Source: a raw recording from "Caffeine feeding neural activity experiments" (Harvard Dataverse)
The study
Five starved, tethered adult female Drosophila expressing GCaMP6f (calcium) and tdTomato (anatomy) in all neurons were imaged in 4-min trials before, during and after drinking sucrose alone (one fly) or with 8 (one fly) or 40 mg/ml caffeine (three flies). Trials of one fly are repeated measures.

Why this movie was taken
It is a post-feeding trial of the sucrose-only control, on an air-supported ball, starting 5.2 min after the start of its feeding trial (8 mg/ml sucrose). Top left: two-photon cross-section of the cervical connective, where axons between brain and nerve cord appear as ellipses, dorsal up (inferred); green GCaMP6f, magenta tdTomato, not motion-corrected. Top right: motion-corrected GCaMP dF/F (black 0 or less, blue 40%, red 100%, orange 200%, yellow 300%, white 400% or more); F0 comes from this trial's dim frames, background is masked, and residual motion can mimic signal, mainly at edges. Bottom: synchronised side camera, head right. 243 frames, 0.986 s each, cover 0-239.5 s; each averages 16 scans, and moving legs or ball blur. About 0.48 µm/px across in the two-photon view; side-view scale unknown.

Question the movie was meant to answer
What do connective axon activity and the fly's behaviour look like after a meal without caffeine, for comparison with the caffeine-fed flies?

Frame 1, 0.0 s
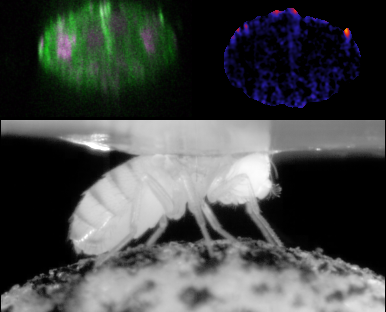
The cervical connective is the fly's neck cable: descending axons carry commands from the brain to leg and body circuits in the nerve cord, and ascending axons report movement and body state back. When an axon fires, calcium enters and GCaMP6f brightens, while tdTomato marks its presence regardless of activity. This trial asks what that traffic looks like, and what the fly does, minutes after a sugar meal without caffeine. Sucrose should be raising circulating sugar and relieving hunger, and in other work fed flies generally explore less than starved ones.

At the start the fly is standing quietly. Its visible legs are planted on the ball and sharply resolved even though the frame averages about a second, and no extended proboscis is evident. The abdomen is rounded, which fits a filled crop, though without a pre-meal view that is only a guess. The connective matches this rest: most axons lie near baseline, with faint, scattered dF/F. A few small spots along the dorsal and lateral rim reach or exceed 100%, but edge signals may be residual tissue motion. The paired lateral regions where tdTomato dominates probably hold axons with low resting calcium or relatively little GCaMP, so a quiet region is not an empty one.

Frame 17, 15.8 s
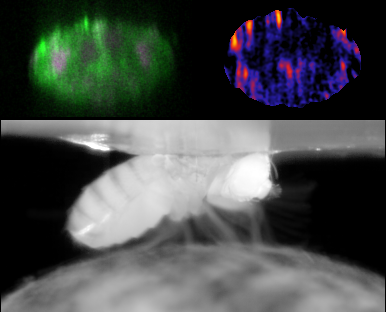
The fly has switched from rest to vigorous movement, and activity in the connective has risen with it. Through 12.9 s it stood on a still ball with only small foreleg adjustments, but its mouthparts were busy. A rounded form beneath the head, probably the proboscis, was out by 4 s and then lengthened and drew back every two to three seconds (long at 5.9, 8.9-9.9 and 11.9 s, short at 7.9, 10.9 and 12.9 s). Resting flies often do this spontaneously in other work [PMC10076225]. Most axons meanwhile settled to near baseline, which fits proboscis motor neurons that lie in the brain [PMC5315463]. The early rim spots faded as the connective drifted back by about 5 µm, so they may have been motion.

By 15.8 s the legs are smeared, foreleg sweeps reach ahead of the head, the abdomen is lifted and the ball's pattern is blurred by rotation, which suggests a walking or struggling bout. GCaMP dF/F now exceeds 100% in dorsolateral and ventrolateral axons on both sides and in a patch near the midline, with the strongest dorsal signals on one side. Such broad recruitment probably combines descending drive with ascending feedback; in other work many neck axons of both kinds report walking [PMC9605690, PMC10076225]. The connective also shifted, so rim amplitudes remain uncertain. The sugar-fed fly can clearly still move vigorously, but one bout does not reveal a feeding effect.

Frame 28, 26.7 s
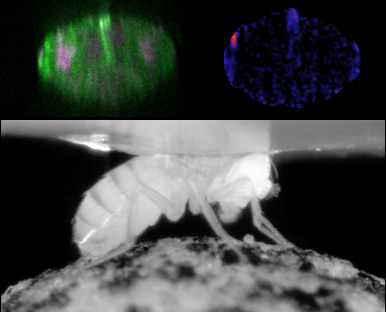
The bout has ended, and the neck traffic has collapsed with it, but not all at once. While the legs and ball kept moving, both ventrolateral axon groups strengthened to a broad peak around 20-22 s, so this was sustained recruitment rather than a brief start command. By 24.7 s the ball was still, and ventrolateral and midline signals had mostly faded, yet dorsolateral spots on both sides stayed near or above 200% while faint foreleg sweeps continued. By 26.7 s, with the legs planted and the abdomen lowered, only one dorsolateral spot and a weak dorsal midline signal remain.

The order suggests separate populations: ventrolateral and midline axons may follow whole-body locomotion, while dorsolateral ones may relate to foreleg movement. GCaMP6f usually decays within about a second, so continued firing is plausible, though rim motion remains a rival explanation. From 25.7 s a rounded form hangs beneath the head, separate from both forelegs, which stand in view. It is probably the proboscis, extending again as the fly comes to rest.

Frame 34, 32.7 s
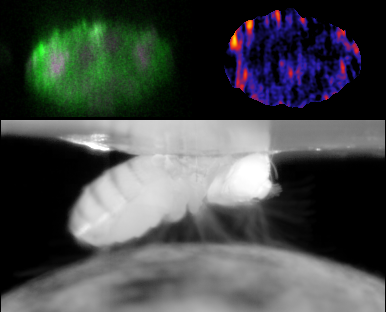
The fly has rested for about four seconds and then launched a second bout, which recruits much the same axons as the first. Through 29.7 s its legs stayed planted and the connective fell to near baseline. Meanwhile the form beneath the head lengthened slightly again by 28.7 s and drew up by 29.7 s, as a retracting proboscis would, with no clear rise in neck traffic.

By 30.7 s the forelegs sweep ahead of the head and the ball turns, and dorsolateral axons are already bright, with one spot near 200%. Ventrolateral and midline axons start weakly, then climb past 100% in places by 32.7 s as the abdomen lifts. Dorsolateral axons thus rise strongly first, as they had faded last, which supports separate populations, but forelegs and ball started within the same frame, so it cannot tie them to the forelegs alone. The slower climb could reflect growing drive, accumulating feedback or calcium build-up. Tissue shift and blur keep the rim uncertain, but the repeated midline rise strengthens a real movement link.

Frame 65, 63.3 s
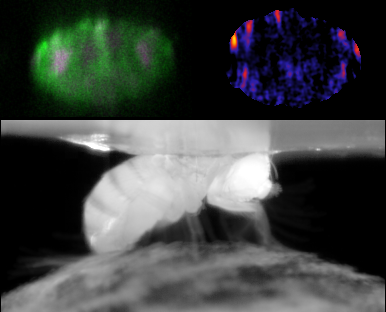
The fly keeps moving almost without a break from 30.7 s, apart from brief halts of the ball, and its ventrolateral and midline axons wax and wane within that long bout. They are strongly recruited with the abdomen raised and extended (32.7-37.6 s, again at 58.4 s). At 42.6, 47.5 and 63.3 s the abdomen is curled down toward the ball and the legs still move, at 47.5 s with the hindlegs sweeping behind, yet midline activity is weaker and ventrolateral spots are patchier. Posture alone does not explain this, because at 61.4 s the abdomen is also curled, the ball is heavily smeared and both groups are strong again. These axons therefore probably track vigour or a particular movement rather than abdominal posture or locomotion as such.

At 53.4 s the ball nearly stops and the legs blur only a little, but the forelegs still sweep ahead of the head. Ventrolateral and midline traffic drops to about half its recent level, while dorsolateral spots persist and a dorsal near-midline spot approaches 200%. This further supports separate populations and leaves a foreleg link for the dorsal ones open, although lingering calcium or rim motion could contribute.

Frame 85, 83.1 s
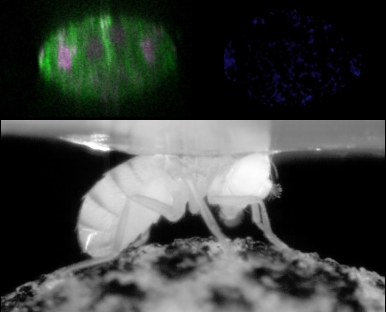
The fly breaks its long bout into short bursts and pauses, and traffic through the neck falls to one of its lowest levels so far. In brief halts at 66.3 and 74.2 s the ball is still, a rounded form hangs below the head, and neck activity drops within a second, leaving mainly one outer dorsolateral spot. Between the halts, at 70.3 s, all legs and the ball move, dorsolateral axons exceed 200% and ventrolateral axons join them.

At 75.2 s the forelegs sweep widely, up to the antennae, with the ball turning only a little, yet dorsolateral and ventrolateral signals are weak. They rise from 76.2 to 78.2 s as the ball turns and the legs blur. Broad foreleg sweeping alone is therefore not enough to drive the dorsolateral axons strongly. By 80.2 s the legs are planted and almost all axons are near baseline.

From 81.2 s the rounded form is out again, well clear of the foreleg femur, and at 83.1 s it hangs below the head. This is very probably the proboscis extending during rest. Connective activity does not rise, which makes sense because proboscis motor neurons lie in the brain [PMC5315463] and their commands need not cross the neck. Whether the extension relates to the meal is unknown.

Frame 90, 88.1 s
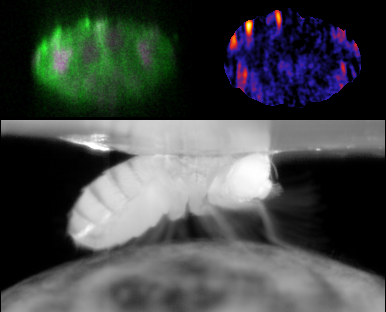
The fly finishes a proboscis extension and then launches another whole-body bout, and only the bout strongly recruits neck axons. The rounded form beneath the head lengthens toward the ball through 85.1 s and is gone by 86.1 s, while the connective stays near baseline. This stretching and withdrawal strengthens the proboscis reading and fits control largely within the brain.

Foreleg sweeps appear faintly ahead of the head at 85.1 s and grow at 86.1 s with the ball still, yet dorsolateral axons barely respond. That weakens the earlier foreleg link: sweeping alone is not enough, although its vigour or which leg moves may matter. At 87.1 s the ball turns, the other legs blur and the abdomen lifts. Dorsolateral and ventrolateral axons then rise together, and by 88.1 s dorsal spots on one side exceed 200%, with weaker, diffuse midline activity. This probably combines motor commands with movement feedback, but simultaneous tissue shift leaves the rim amplitudes uncertain.

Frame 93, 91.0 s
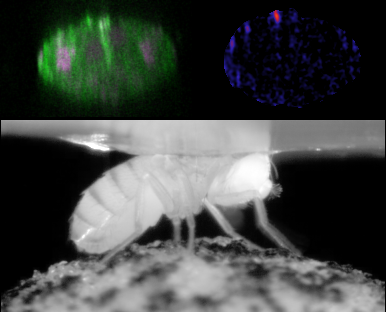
The fly stops this bout within about two seconds, and neck traffic falls in the same order as after the first. At 89.1 s the ball is already slowing while the legs still blur. Dorsolateral and ventrolateral axons remain active on both sides, with weak diffuse midline signal. By 90.1 s the ball is still and only faint foreleg sweeps continue. Ventrolateral and midline signals have mostly collapsed, but dorsolateral spots outlast them, especially on one side. Lingering calcium, foreleg activity or rim motion could explain that tail.

By 91.0 s the legs are planted and nearly all axons are close to baseline. A dim, rounded form now hangs beneath the head, separate from the foreleg femur, probably another proboscis extension following a bout. One dorsal near-midline spot exceeds 100% after looking weaker a second earlier. It might accompany the extension, but the 83-86 s extension showed no clear rise, and this spot lies on the motion-prone rim.

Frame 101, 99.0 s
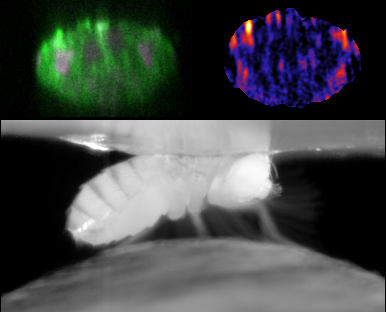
The fly makes one brief step-like adjustment and then a vigorous bout, and neck traffic scales with the difference. By 92.0 s the form beneath the head has drawn up against it, consistent with proboscis retraction, while the axons stay quiet. At 94.0 s the forelegs sweep, the other legs take new positions and the ball shifts, but only a dorsal near-midline spot exceeds 100%, with faint lateral and midline signal. A second later the legs are planted and the connective is near baseline.

That near-midline spot came with a proboscis extension at 91.0 s, but returns with leg adjustment and again in the bout, so it is not specific to the proboscis. Faint foreleg sweeps at 96.0 s again recruit almost nothing. By 98.0 s, with the ball spinning, dorsolateral axons on one side reach about 300% and both ventrolateral groups join, persisting through 99.0 s. Midline signal stays modest although the abdomen is lifted, which favours vigour or movement type over posture. Tissue shift may inflate the rim peaks.

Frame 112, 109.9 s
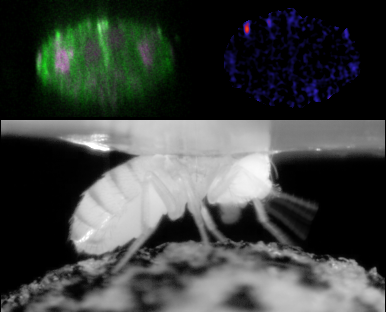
The fly is switching quickly between whole-body movement, foreleg movement and pauses, and the axon groups follow these states differently. The bout continues at 100.9 s. By 102.9 s the ball is still and most axons are quiet, then a short bout at 103.9-104.9 s recruits dorsolateral and ventrolateral axons again. At 105.9 s the ball has stopped and the middle and hind legs are planted, so the ventrolateral signal falls to about half and fades further.

The dorsolateral axons now split. The outer spot drops away steadily over the next four seconds. The inner, more dorsal one stays near 300% through 108.9 s while the forelegs sweep up to the level of the antennae, and a dorsolateral spot on the other side also brightens at 106.9-107.9 s. Four seconds is far too long for GCaMP6f decay, and neighbouring axons fading at different rates argue against one shared rim shift. The inner axons therefore probably keep firing with this foreleg action. Weak sweeping at 85-86 and 96 s recruited little, so vigour or recent locomotion may matter.

A rounded form hangs below the head at 102.9 and 109.9 s, probably the proboscis again extending in pauses after bouts. Most axons are then near baseline. One dorsolateral spot exceeds 100% at both times, but a foreleg still waves in front of the head at 109.9 s, so that spot cannot be assigned to the proboscis.

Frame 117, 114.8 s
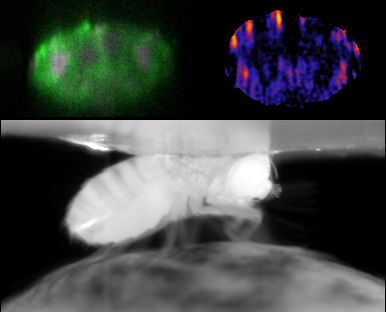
The fly rests with its proboscis probably moving, then starts another whole-body bout that re-engages the connective. At 110.8 s the raised foreleg is back on the ball and the dorsolateral spot has vanished, although the rounded form still hangs below the head. That ties the spot more closely to the foreleg than to the proboscis. The form draws up at 111.8 s and lengthens again at 112.8 s with almost all axons near baseline, again consistent with control within the brain.

At 112.8 s faint sweeps appear ahead of the head while both forelegs are still seen planted, so the movement filled only part of that second. Earlier "ineffective" weak sweeps may likewise have been too brief to build calcium, which weakens my vigour argument. By 113.8 s the ball spins and dorsal and ventrolateral axons rise together; by 114.8 s the ventrolateral groups on both sides and midline patches are stronger as the abdomen lifts. This probably reflects sustained drive and feedback plus calcium build-up; tissue shift leaves the rim peaks uncertain.

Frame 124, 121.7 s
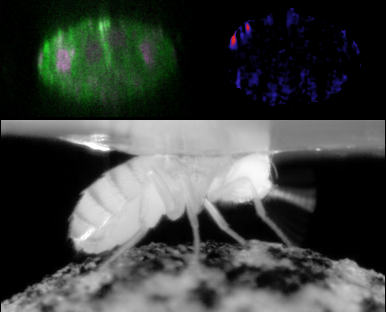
The fly sustains this bout for about six seconds, then stops, and the axon groups again drop out in sequence. Within the bout the ventrolateral groups dip twice. At 115.8 s the dip comes as the ball's texture is slightly less smeared, which would fit locomotor intensity, but at 117.8 s they dip again while the ball is still heavily smeared and the abdomen is shifting. They then climb to a broad, two-sided peak at 119.8 s, when the midline patches that peaked a second earlier have already faded. Changing command or feedback from particular leg movements therefore fits better than ball speed or simple calcium build-up.

By 120.7 s the ball is still and the ventral signals have fallen sharply, while dorsolateral spots outlast them as foreleg sweeps continue. At 121.7 s two spots on one side remain just above 100%, while one foreleg, probably the far one, waves in front of the head and the other visible legs stand planted. This again links dorsolateral activity to foreleg use, perhaps of one leg, although lingering calcium or rim motion may contribute.

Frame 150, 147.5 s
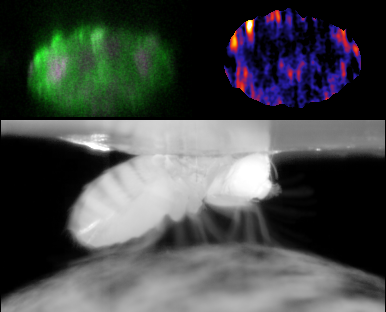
The fly takes its longest rest so far, about 24 s with the ball still, and spends most of it extending its proboscis before whole-body movement resumes. One foreleg still waves ahead of the head until 125.7 s, yet the dorsolateral spots were nearly gone by 122.7 s. This corrects my recent foreleg reading: even a conspicuous wave is not sufficient, so the tail at 121.7 s may partly have been lingering calcium, or a particular kind of foreleg movement.

With the legs planted, the form beneath the head reaches toward the ball and draws up at least seven times between 127 and 143.5 s, roughly every two seconds. Most axons stay near baseline throughout, with no visible ramp, even as the abdomen shifts at 143.5 s. In other work a class of ascending axons ramps up over such trains of proboscis extensions during rest [PMC10076225], so a small signal could be missed here.

The restart is staggered. At 144.5-145.5 s the legs shuffle and the forelegs sweep with the ball turning little, and the inner dorsolateral axon is already strong, past 150% by 145.5 s, with ventrolateral axons still low. By 147.5 s ball and legs blur and dorsal, lateral and midline axons are recruited together. One dorsolateral spot exceeds 300%, but tissue shift may inflate it.

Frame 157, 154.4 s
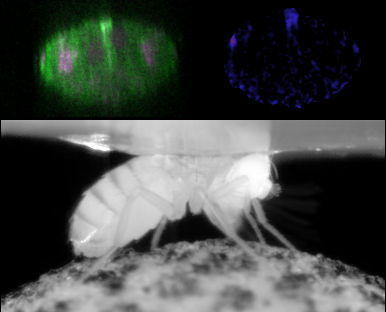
The fly sustains this bout and then stops, and the axon groups again leave activity at different times. Ventrolateral axons are strong on both sides through 149.4 s. At 150.4-151.4 s they have weakened although the ball is most heavily smeared, whereas at 148.5 s they were strong with the ball less blurred. That again argues that they do not simply follow ball speed; particular leg forces or a changing command may matter more.

At 152.4 s the ball has almost stopped while the forelegs sweep broadly. Dorsolateral axons still reach 200%, and ventral signals are only slightly below their late-bout level. The separation comes a second later: at 153.4 s the legs are mostly planted, ventrolateral signal is down to about a quarter, and the outermost dorsolateral spots on both sides keep about half of theirs. The connective is then fairly sharp, so rim motion explains them less well. By 154.4 s they have nearly vanished despite faint foreleg sweeps, again showing that sweeping is not enough. Lingering calcium may contribute to the tail.

A dim form now hangs beneath the head, probably the proboscis extending again in a pause. Only a weak dorsal near-midline signal remains, itself fading.

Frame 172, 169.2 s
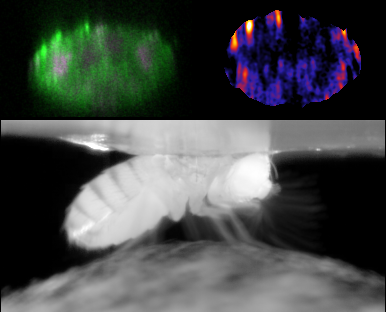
The fly makes a bout, rests for several seconds with its proboscis probably moving, then starts another bout that recruits nearly the same set of axons. At 156.4 s the ball and legs blur, and dorsolateral axons exceed 200%, joined by ventrolateral axons on both sides and patches near the midline. At 169.2 s this pattern returns, with one dorsolateral spot above 300%. This suggests a repeatable locomotor state combining command and feedback, but the connective shifts in each bout too, so repetition does not rule out motion at the rim.

By 159.3 s the legs are planted, no foreleg sweep is visible and the connective is sharp, yet a dorsolateral spot persists on each side. That further weakens the foreleg and rim-motion explanations; lingering calcium or a slower post-bout signal fits better.

From 162.3 to 166.3 s the form beneath the head changes length while the legs stay planted, probably repeated proboscis movement. Most axons stay near baseline, with only a faint dorsal near-midline spot at 162-164 s, again consistent with control within the brain.

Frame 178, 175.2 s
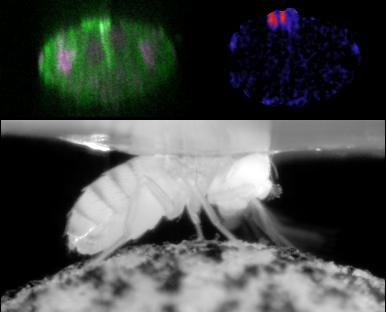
The fly completes this bout and stops, and this time the dorsal near-midline axons, not the dorsolateral ones, carry the longest-lasting signal. During the bout the ventrolateral axons weaken as the ball slows at 171.2 s and, with midline patches, recover under strong rotation at 173.2 s. They stay weak at 172.2 s although rotation has picked up, so speed alone does not explain them.

By 174.2 s the ball is still and the middle and hind legs are planted. Ventrolateral signals collapse and dorsolateral spots linger, while adjacent dorsal near-midline axons, rising since 173.2 s, peak above 200%. A second later the dorsolateral spots have nearly gone, yet the near-midline ones still exceed 100% as forelegs sweep ahead of the head.

A rise that peaks after the ball stops suggests a stopping or foreleg-related signal rather than locomotor drive. The dorsal rim also bulges here, so tissue shift could contribute. A form beneath the head may be the proboscis, but foreleg overlap prevents linking it to these axons.

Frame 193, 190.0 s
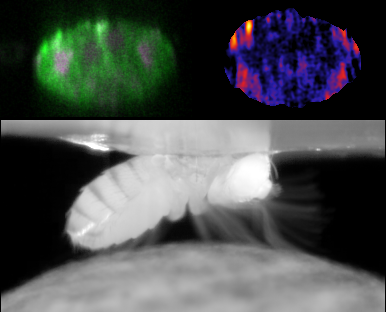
The fly rests for several seconds, probably extends its proboscis repeatedly, then begins another bout in which the axon groups vary independently. From 177.2 s its legs are planted and the dorsal near-midline signal fades, but one dorsolateral spot near 100% appears on the side opposite the usual strongest ones. It holds to 181.1 s with the body still and the connective sharp, so sustained firing in one or a few axons is plausible, though it sits on the rim. The form beneath the head is long at 177.2, 179.1 and 181.1 s and drawn up at 178.1 s, while the spot stays steady, so it does not follow each extension. The longer train at 127-143 s had no such steady spot, so a link to the proboscis is doubtful.

At 182.1 s brief foreleg sweeps again recruit almost nothing. By 185.1 s the ball spins, and dorsolateral, ventrolateral and midline axons are active. Rotation then eases at 186-187 s and resumes. At 188.0-189.0 s ventrolateral and outer dorsolateral axons stay weak although the ball spins, whereas the inner dorsolateral axon exceeds 300% as the forelegs sweep vigorously; by 190.0 s the others recover. This supports separate populations, with the outer dorsolateral axons sharing the ventrolateral dip and the inner one going its own way.

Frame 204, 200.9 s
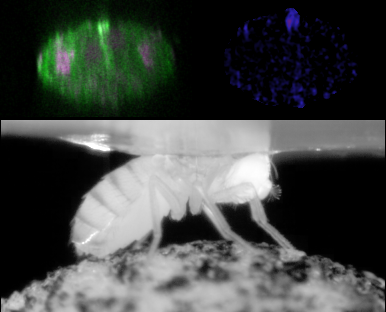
The fly ends the bout, keeps its forelegs moving for about four seconds, then rests, and neck traffic narrows in step. From 190.0 to 194.0 s the ventrolateral axons weaken on both sides although the ball is most smeared at 194.0 s, again arguing that they do not simply encode speed. Dorsolateral axons stay above 200% on the stronger side, and dorsal near-midline spots appear.

By 196.0 s the ball is nearly still and other legs are planted, with a pair reaching forward, probably middle legs bracing the body, while both forelegs leave the ball and sweep from antennal height downward. This could be reaching or head grooming; the averaging hides which. The inner dorsolateral spot outlasts the rest, still above 100% at 198.9 s, while its outer neighbour has faded, and low ventrolateral signal also persists until the sweeping stops. That is too long for GCaMP6f decay alone. It repeats the split seen at 106-109 s, so firing of the inner axons with this foreleg action is plausible. Tissue shift at 198.9 s keeps rim motion a rival.

At 200.9 s the visible legs are planted and most axons are at baseline. Only a weak dorsal near-midline signal remains, without clear proboscis extension.

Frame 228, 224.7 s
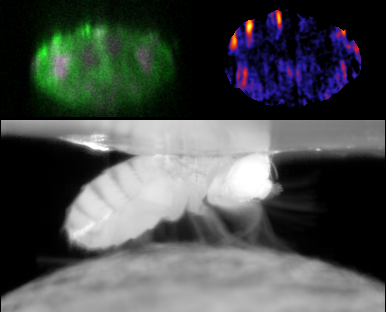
The fly rests with its proboscis probably moving, moves moderately, rests again, then starts a much more vigorous bout, and different axons dominate in the two bouts. A rounded form appears below the head at 201.9 s and lengthens and shortens through 210.8 s, while axons sit at baseline and the dorsal near-midline signal has gone after one brief return at 201.9 s. The form's return at 219.7-221.7 s, again in near silence, further supports control within the brain.

The moderate bout begins at 211.8 s. At 213.8 s the ball is heavily smeared and the forelegs sweep broadly, and ventrolateral axons and a dorsal near-midline spot are well recruited, yet dorsolateral axons stay below 100%. At 214.8-216.7 s the forelegs keep sweeping up to the antennae with the ball still or turning little, and dorsolateral signal is again modest. By 224.7 s the ball is heavily smeared, all visible legs blur and the abdomen lifts; now dorsolateral axons on one side reach about 300%, with ventrolateral and midline axons joining. Neither ball rotation nor foreleg sweeping is therefore enough to predict dorsolateral activity, and ventrolateral axons can be recruited without it.

The near-midline spot at 212.8 and 224.7 s lies lateral to that at 200.9 s, so my single "near-midline" label probably lumped different axons, making the stopping interpretation less secure.

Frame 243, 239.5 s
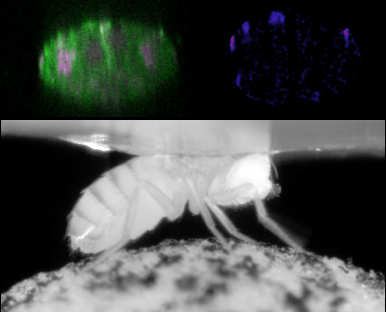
The fly winds down its last vigorous bout, rests with its proboscis probably moving, then stirs again, and neck traffic narrows at each step. At 227.6 s the ball is far less smeared than at 224.7 s, yet dorsolateral axons exceed 300% and ventrolateral axons are just as strong, again arguing against a simple speed code. By 229.6 s the ball is still and ventrolateral signals have halved, while dorsolateral ones still exceed 200% as the forelegs sweep. Both fall away over the next two seconds.

At 231.6 s a tapered form reaches toward the ball, it is long again at 233.6 s, and by 234.6 s it is short and rounded beside the foreleg, probably a retracting proboscis, with nearly all axons at baseline. At 235.5-236.5 s the fly stirs: the forelegs sweep, the ball shifts a little, and dorsolateral axons on both sides brighten, joined by moderate ventrolateral signal. By 237.5 s the ventrolateral part has gone, and a raised foreleg accompanies one dorsolateral and one near-midline spot; these fade by 239.5 s with a hindleg repositioned.

This sugar-fed fly thus alternated movement with quiet, but only pre-feeding and caffeine trials could show what the meal changed.

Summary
The neck connective carries descending commands to the body circuits and ascending reports of movement and body state. In this sugar-fed fly, its traffic followed switches between rest and whole-body movement; the ball turned in about half of the frames. During quiet standing (7-13, 83, 127-143, 204-210 s) most axons sat near baseline. During bouts (for example 15-24, 31-65, 87-89, 114-120, 146-152, 168-173, 224-229 s) the legs blurred, the ball turned, and dorsolateral and ventrolateral axons brightened on both sides, often with midline patches. This probably mixes drive with movement feedback.

The dorsolateral axons behaved as at least two sets. The outermost spots, mirrored on the two sides, rose and fell together and faded more slowly than ventrolateral axons when a bout ended: two seconds later they kept about a third of their bout level, ventrolateral axons about a tenth. An inner, more dorsal axon or group often stayed active while the forelegs swept with the ball still (106-109, 196-199 s), but not always (75.2, 122-126, 214-217 s). Neither foreleg sweeping nor ball rotation alone explained any group. During rests the proboscis probably extended again and again (4-12, 81-85, 110-113, 127-143, 158-167, 177-182, 202-210, 219-222, 231-234 s) with little change in most axons.

The connective shifts during bouts. At the inner dorsolateral spot GCaMP more than doubled while tdTomato stayed level, so that rise is probably calcium. At the outer rim tdTomato also rose somewhat, so amplitudes there are less certain.

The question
The movie answers partly. It shows clearly what one sucrose-fed fly did about 5-9 min after its feeding trial began: bouts of movement alternated with rests, with a matching rise and fall in connective activity. Frames at 83.1 s (rest, near-silent axons) and 114.8 and 169.2 s (movement, similar recruitment) show this best. I saw no strong connective-wide activity without body movement, which is a useful reference for the caffeine flies. It cannot show what the meal changed: there is no pre-feeding trial of this fly here, the control is a single fly, and F0 taken within the trial would hide a lasting shift in baseline. Flies also differ greatly: in unfed trials of two other starved flies from the same dataset, the ball turned in about 6% and 66% of frames.

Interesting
The outer dorsolateral axons outlast ventrolateral ones after the ball stops, once with a quiet body (159.3 s). They may carry a slow post-movement state or lingering calcium. I am fairly confident of the order, but not of the cause. The inner dorsolateral signal may carry a particular foreleg action, with moderate confidence. In other work walking-related descending axons are spread through the dorsal connective and head-grooming ones lie mostly ventrally [PMC9605690], while some ascending neurons report foreleg-dependent behaviours [PMC10076225]. Faster imaging of identified lines, with tdTomato motion correction and leg tracking, would test both.

The probable proboscis extensions come in trains during rests, about every two seconds at 127-143 s, while most axons stay quiet. They need not reflect the meal: both unfed starved flies show similar extensions, and resting flies often make them spontaneously [PMC10076225]. My confidence is fairly high for the movement and low for any link to feeding. A closer head camera, counts in fed and unfed flies, and imaging of the ascending axons known to ramp during such trains would test it.

Ventrolateral axons weaken on both sides within bouts despite continued rotation (117.8, 150-151, 188-189 s) and were recruited without strong dorsolateral activity at 213.8 s. They may encode leg forces or a particular command. My confidence is low, because tissue shift could contribute. Tracking joints and ball rotation, then silencing leg proprioceptors, would help separate feedback from command.

